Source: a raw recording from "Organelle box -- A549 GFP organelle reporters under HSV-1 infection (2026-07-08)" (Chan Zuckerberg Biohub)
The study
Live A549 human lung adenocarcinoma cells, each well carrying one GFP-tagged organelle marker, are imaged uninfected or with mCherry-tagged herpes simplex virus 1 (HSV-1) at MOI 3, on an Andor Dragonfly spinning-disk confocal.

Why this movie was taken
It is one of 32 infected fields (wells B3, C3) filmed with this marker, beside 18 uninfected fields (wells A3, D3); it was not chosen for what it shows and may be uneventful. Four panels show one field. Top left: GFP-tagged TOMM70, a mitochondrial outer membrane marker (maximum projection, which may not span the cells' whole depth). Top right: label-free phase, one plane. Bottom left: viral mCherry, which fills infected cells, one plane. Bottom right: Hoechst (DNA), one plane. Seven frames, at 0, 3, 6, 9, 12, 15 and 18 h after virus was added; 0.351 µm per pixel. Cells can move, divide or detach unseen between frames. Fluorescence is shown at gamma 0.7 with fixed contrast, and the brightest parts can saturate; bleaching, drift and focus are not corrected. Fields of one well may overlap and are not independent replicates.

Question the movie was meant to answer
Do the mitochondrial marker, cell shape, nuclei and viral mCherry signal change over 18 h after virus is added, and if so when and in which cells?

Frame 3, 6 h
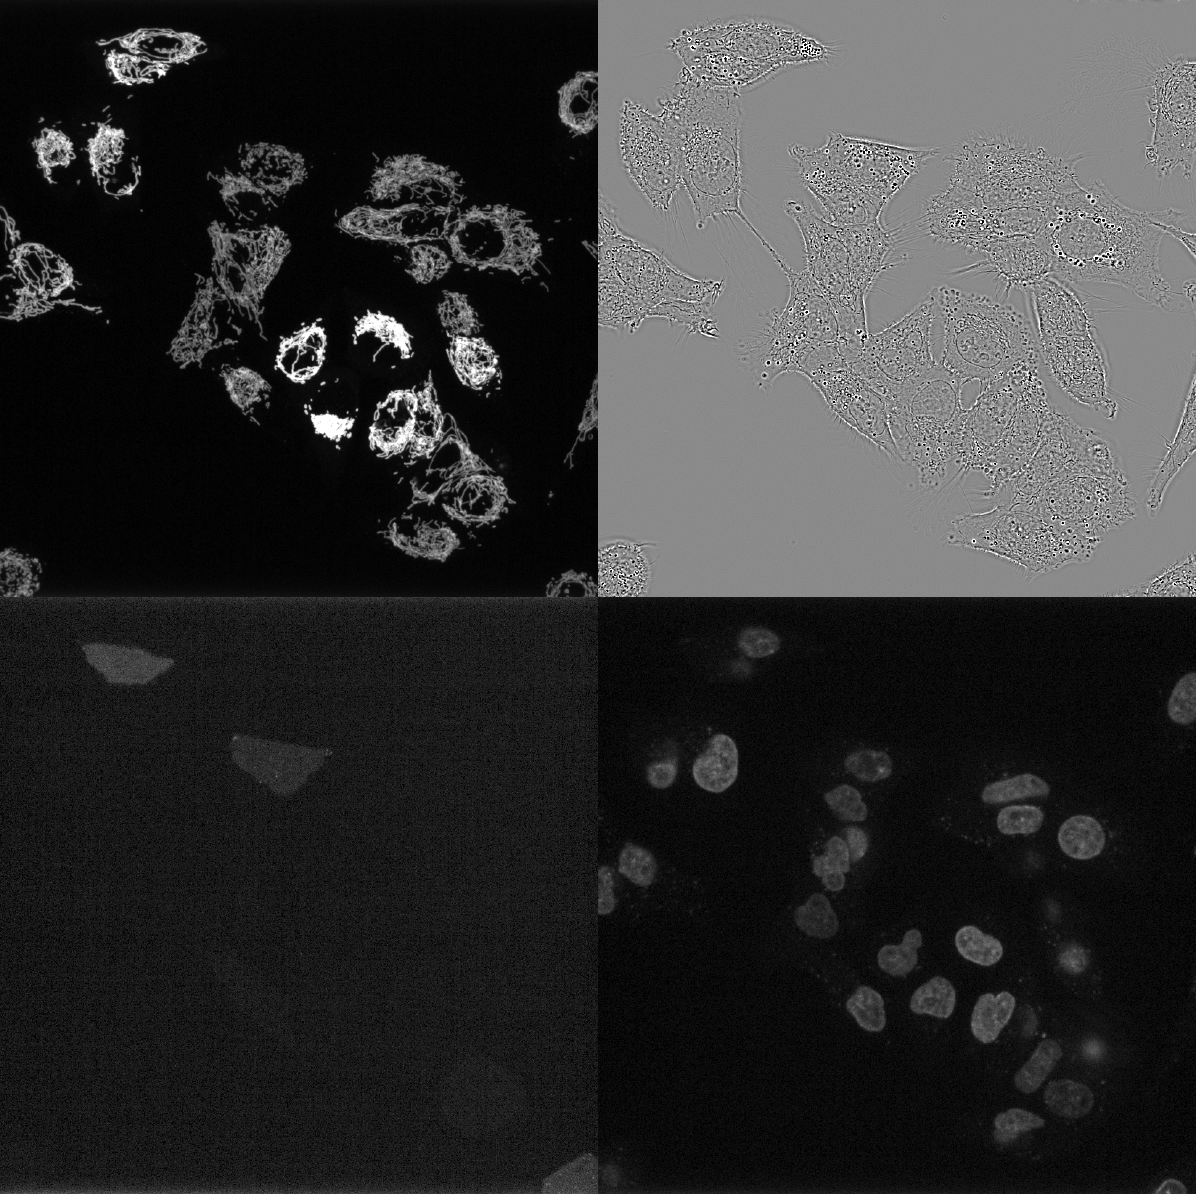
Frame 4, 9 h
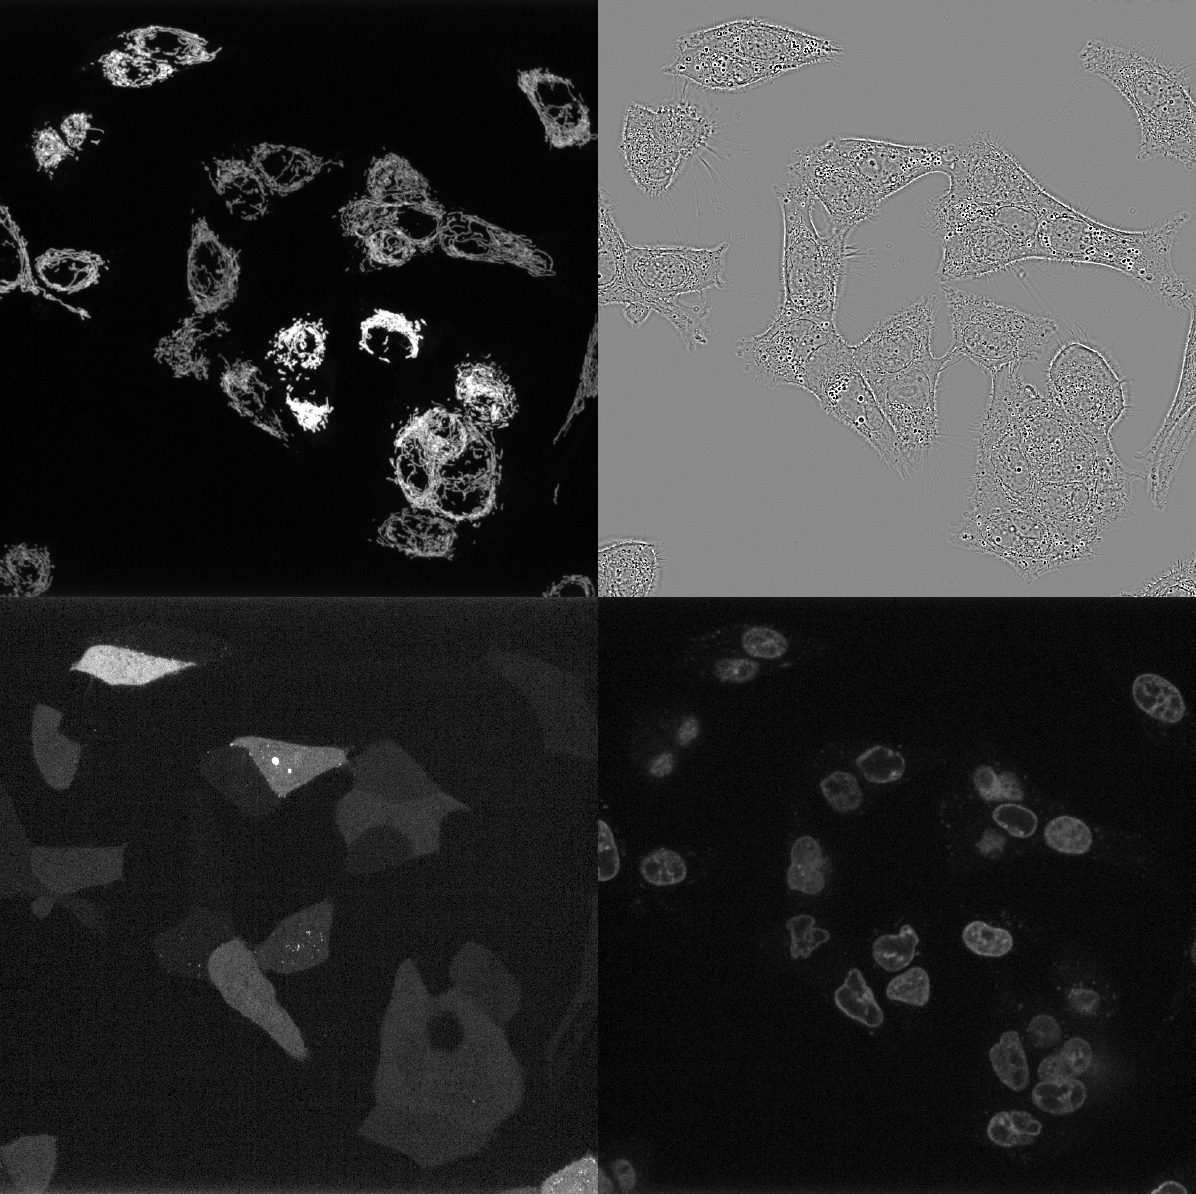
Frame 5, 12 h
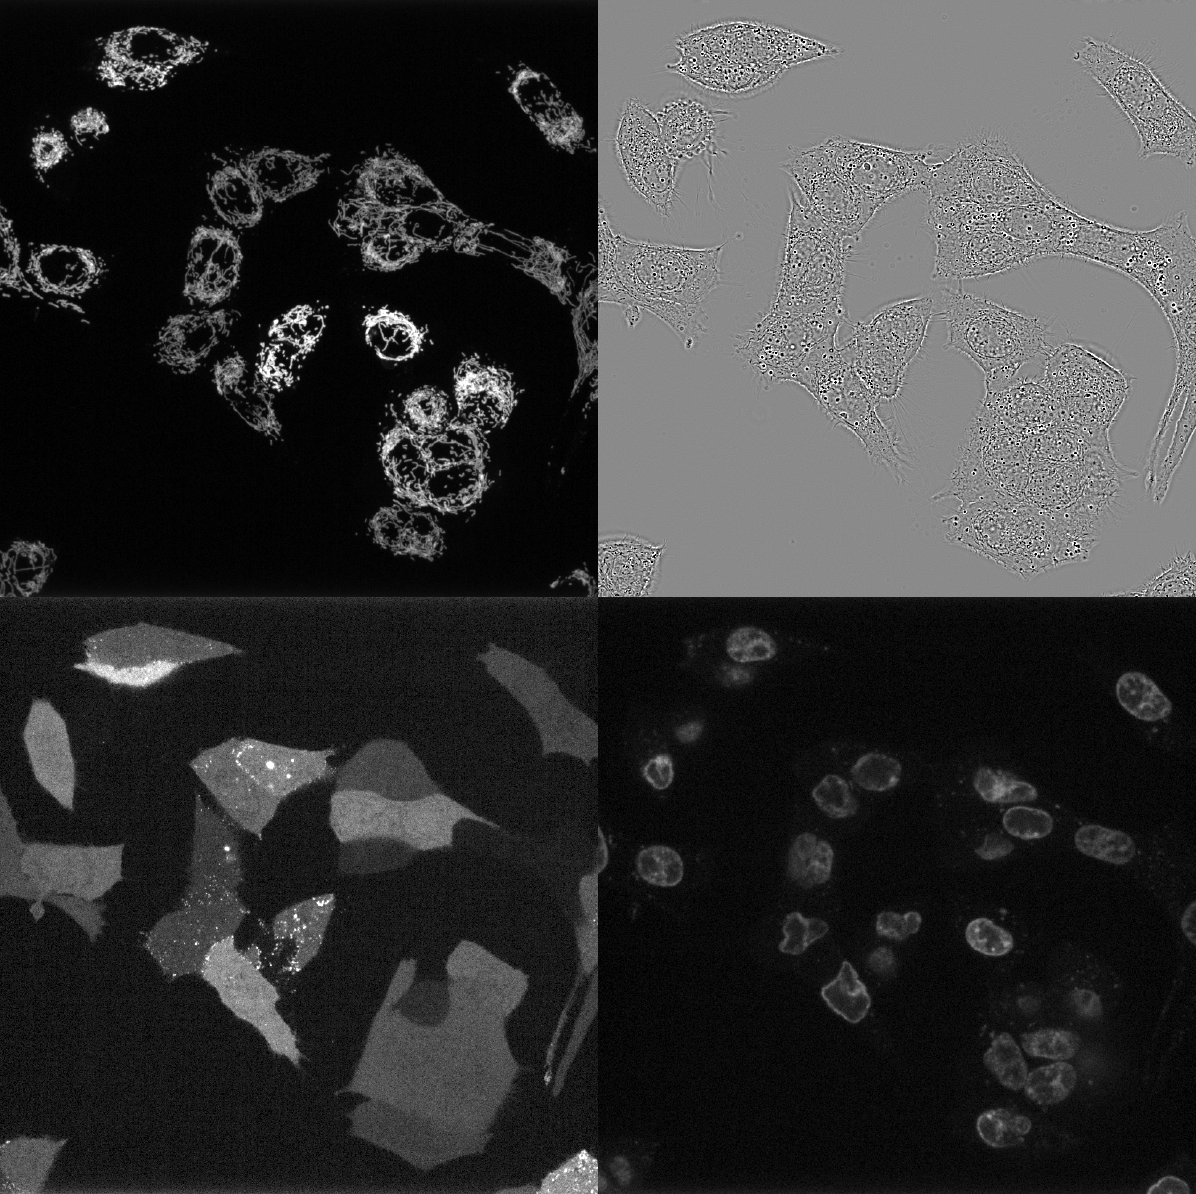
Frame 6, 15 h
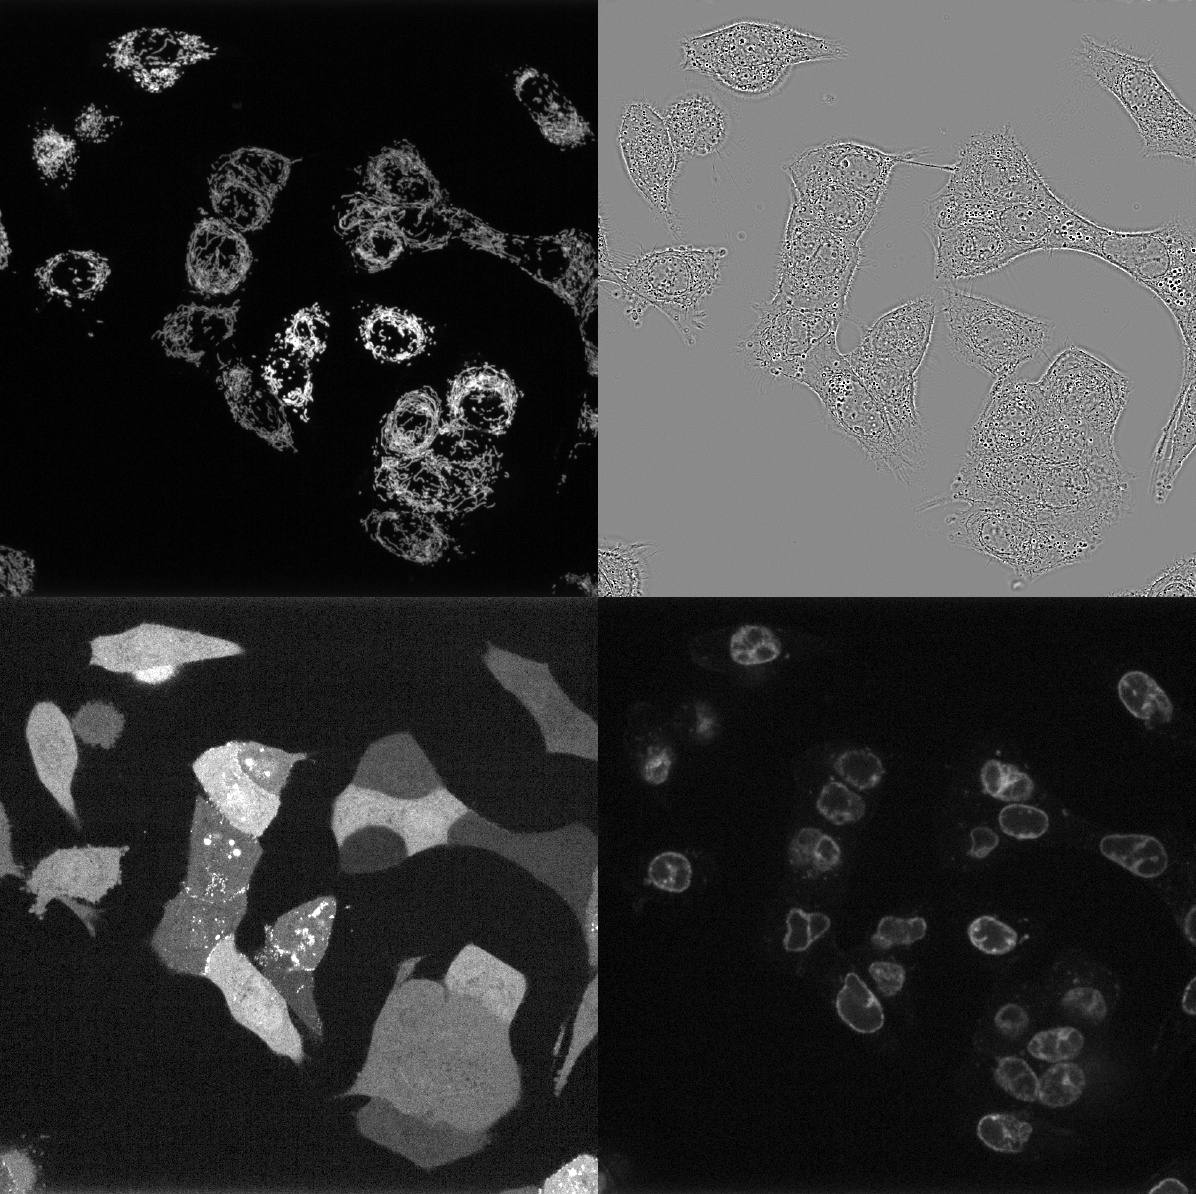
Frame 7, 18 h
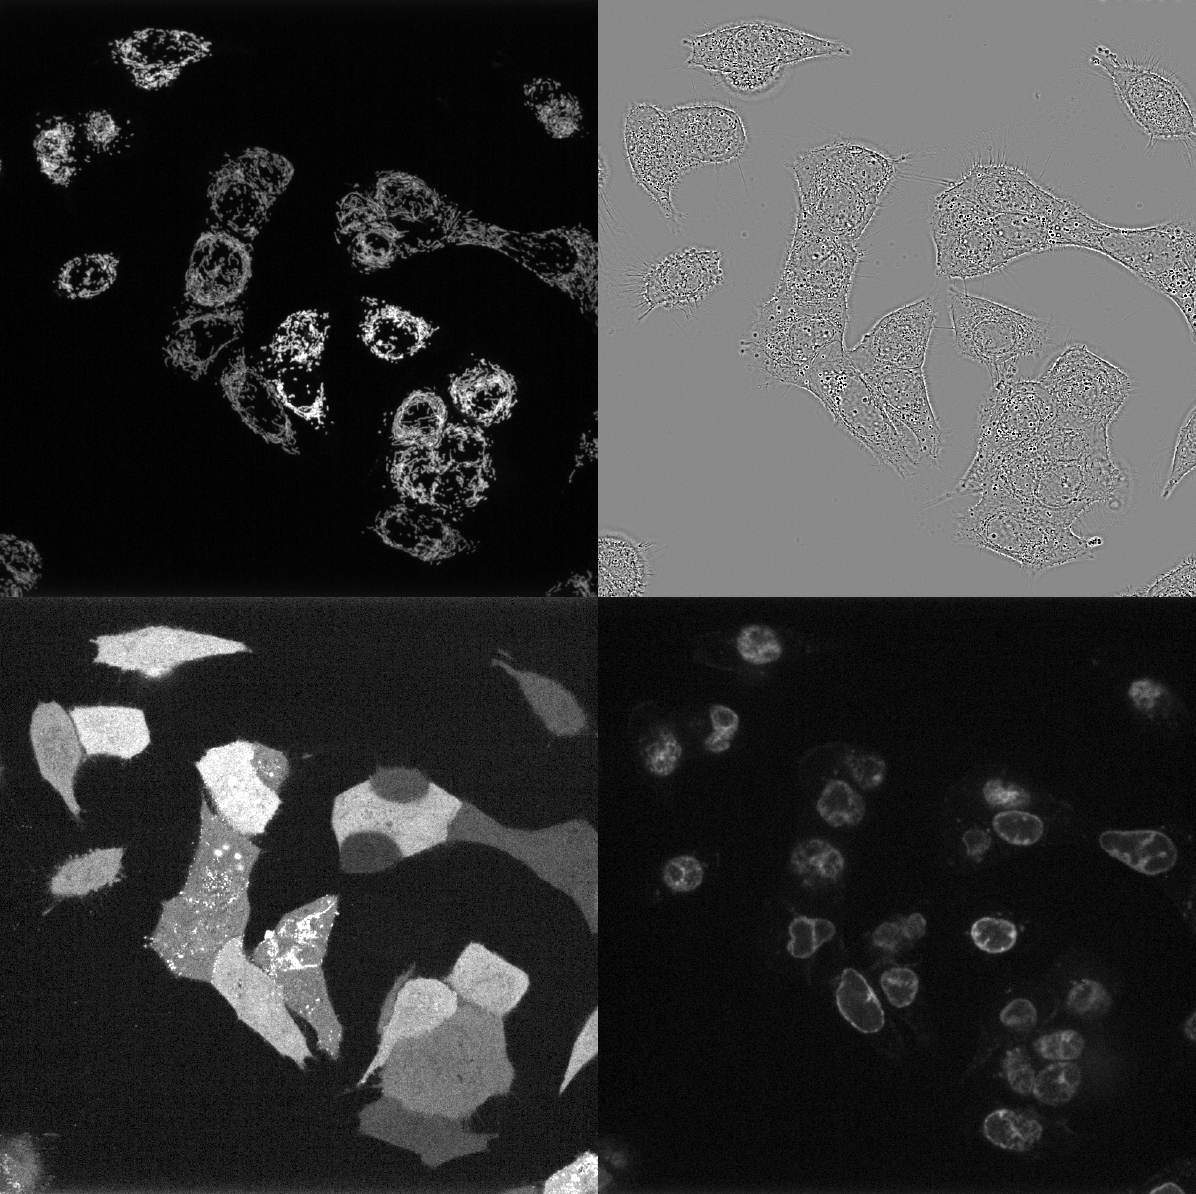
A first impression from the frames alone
Nuclear remodelling and mitochondrial break-up run hours ahead of the viral reporter. In the frames, chromatin is textured at 9 h, moves toward the rim at 12 h and is clearly rimmed around a dark interior at 15 h. The TOMM70 ring breaks up by 15 h, yet mCherry becomes just detectable only at 18 h. Elsewhere in the field cells are usually clearly mCherry-positive when chromatin is rimmed. From established knowledge, HSV-1 replication compartments push host chromatin outward. Inference: infection advanced in the nucleus while the reporter was silenced, lost from that genome, poorly translated or displaced from the imaged plane. If so, reporter-based timing would count some infected cells as uninfected.

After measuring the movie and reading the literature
One infected-looking nucleus almost lacks viral reporter glow
In 1 of the 65 cells whose DNA had clearly moved to the edge of the nucleus 15 hours after red-tagged herpes virus was added, the virus's red signal was still near background, and by 18 hours it reached only a few per cent of the typical level, so the cell looks infected but this was not tested with a viral stain.

The deciding tests, viral DNA or ICP8 staining and an mCherry z-stack, cannot be run on this archive. Infection of the cell described here is inferred.

Herpes simplex virus copies its DNA in nuclear compartments that push host chromatin against the nuclear envelope. One A549 cell shows that change while its virus-borne red reporter stays almost off: 1 of 65 rimmed nuclei at 15 h in four infected fields, and none in the three fields other than the one where it was picked.

The cell was followed through all seven frames. Its rim index rose from 1.07 at 3 h to 1.63 at 12 h and 2.67 at 15 h without shrinkage. Of 362 uninfected nuclei at 9-18 h none exceeded 2.06. Against adjacent empty ground mCherry was +0.3 and +0.4 at 9 and 12 h, +2.9 at 15 h and +5.8, in the shape of the cell, at 18 h. The median infected nucleus then reads about 410 above floor.

The first reader's 'hours ahead' is weaker than it looks. The rim leaves the uninfected range only at 15 h, and mCherry leaves it at 18 h: one frame, or none if the marginal 15 h signal counts. Nor was the nucleus early: it sat at the 61st to 75th percentile of infected nuclei at 9-15 h, while its mCherry was the lowest from 12 h. The firm finding is amplitude: a strongly rimmed nucleus with a few per cent or less of the usual reporter. Of 48 tracked rimmed nuclei it alone never became clearly red.

Mitochondrial break-up is visible but stays within uninfected values, and one metric showed nothing.

Two of three other infected fields each hold a milder case, rimmed with dim, flat mCherry. I infer a continuum of reporter output with this cell at its end. Reporter timing did not often miss infected cells: only this nucleus of 104 segmented at 18 h was below 20 units.

Hoechst and mCherry are single planes, so projection made neither the rim nor the darkness. A missed mCherry plane is unlikely: the signal fills nuclei elsewhere and neighbours are bright. Non-viral condensation in an infected well is not excluded.

No paper accompanies the record, which does not name the reporter's promoter. Infected cells negative for a late reporter are known (PMC12153267), as are variable reporter timing (PMC10901367) and concurrent compartment growth and marginalisation (PMC6832731). What remains is one live, rimmed, nearly reporter-dark nucleus. Eight searches found no report of one, which does not establish absence.

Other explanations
1. mCherry lay outside the imaged plane. Not excludable without a z-stack. Against: mCherry fills nucleus and cytoplasm of positive cells, the Hoechst nucleus is sharp, neighbours are bright in the same mCherry slice, and the faint 18 h signal fills the cell outline. The Hoechst and mCherry slices are not documented as the same plane. About 0.07.

2. Uninfected cell with non-viral chromatin condensation (stress, early death, bystander). For: some uninfected nuclei reach 1.7-2.06, Hoechst exposure is repeated, and the target's 9-12 h values fall in that range. Against: at 15-18 h it exceeds all 362 controls, with no shrinkage or detachment. Controls are uninfected wells, so bystander stress in an infected well is not controlled. About 0.14.

3. Ordinary late or secondary infection, with the reporter simply following. For: a trace of mCherry rises from 15 to 18 h. Against: at 15 h, 64 of 65 rimmed nuclei already exceeded 20 units; among 48 tracked rimmed nuclei mCherry crossed 20 before rimming in 26, same frame in 18, later in 4; three of those four were positive in the next frame and the target never crossed. About 0.07.

4. Bright GFP quenching, competing or bleeding. Against: GFP-mCherry Spearman -0.15 to 0.09 at all times; an equally bright TOMM70 neighbour is mCherry-positive. About 0.02.

5. Processing. Hoechst and mCherry are single planes, not projections, so no projection or averaging made the rim or the darkness; only the mitochondrial panel is a maximum projection. A single Hoechst plane can make rim index vary with focus: the main movie's median fell from 1.72 to 1.23 between 15 and 18 h, cause unknown. The result is the same at rim thresholds 1.5-2.3 at 15 and 18 h.

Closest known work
Nearest, PMC12153267 (passages read): HSV-1 with TagRFP-ICP47 and late Venus-Us11 at MOI 5. 25% of HeLa cells were TagRFP+ but Venus-negative, so one reporter can miss infected cells. Differs: no live nuclear scoring, and reporter-low cells carried much less viral DNA. What is left as new: one live cell with a strongly rimmed nucleus and almost no reporter.

PMC6832731 (passages read): live Hoechst and EYFP-ICP4; compartment enlargement and marginalisation concurrent. Same nuclear sign; infection was followed by the EYFP-ICP4 tag itself, and tomography cells were sorted on it.

PMC10901367 (passages read): dual-reporter HSV-1, wide timing variation, late reporter about 6.5 h after the immediate-early one; no late-only cells in the neuron experiment. Differs: no reporter-independent nuclear readout in passages read.

PMC6570482 (passages read): extreme variability and abortive infections. Differs: low cells are read as abortive, not nuclear-advanced.

PMC7948757 (passages read): two-colour time-stamp of organelle changes, including mitochondria. Differs: the reporter is the clock.

PMC5138200 (passages read): CMV-promoter fluorescent recombinants, limited genomes initiating expression. Bears on cause only.

PMC10374626 (passages read): single-cell HSV-1 expression heterogeneity; no such cell in passages read.

PMC8609356 (search abstract only): HSV-1 fragments mitochondria.

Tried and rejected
Against the reading: (a) the rim at 9 and 12 h (1.33, 1.63) is within uninfected values (99th percentile 1.70, maximum 2.06), so the claimed multi-hour lead shrinks to one frame or none; (b) mCherry rises slightly at 15 h (+2.9), a frame earlier than the reader said; (c) no nucleus but the target was below 20 units at 18 h out of 104, so 'some infected cells counted as uninfected' rests on one cell; (d) a weighted skeleton-length metric for mitochondria showed no trend, and the finer metric stays within uninfected values; (e) rim and mCherry are uncorrelated across infected nuclei at 15-18 h (Spearman 0.06, 0.04), so late reporter level does not follow rim in general.

Limits: segmentation omits border, odd-shaped and out-of-focus nuclei; tracking was nearest-neighbour within 22 px; 20 units is an arbitrary cut, above the control maximum of 11.5. The first rim script failed on saving and was replaced. A rimmed cell in B3_4 at (about 145-164, 330) has overlapping cells and cytoplasmic Hoechst dots and reached 63-80 units, so it is not counted as a repeat. GFP brightness as a cause was tested and rejected.

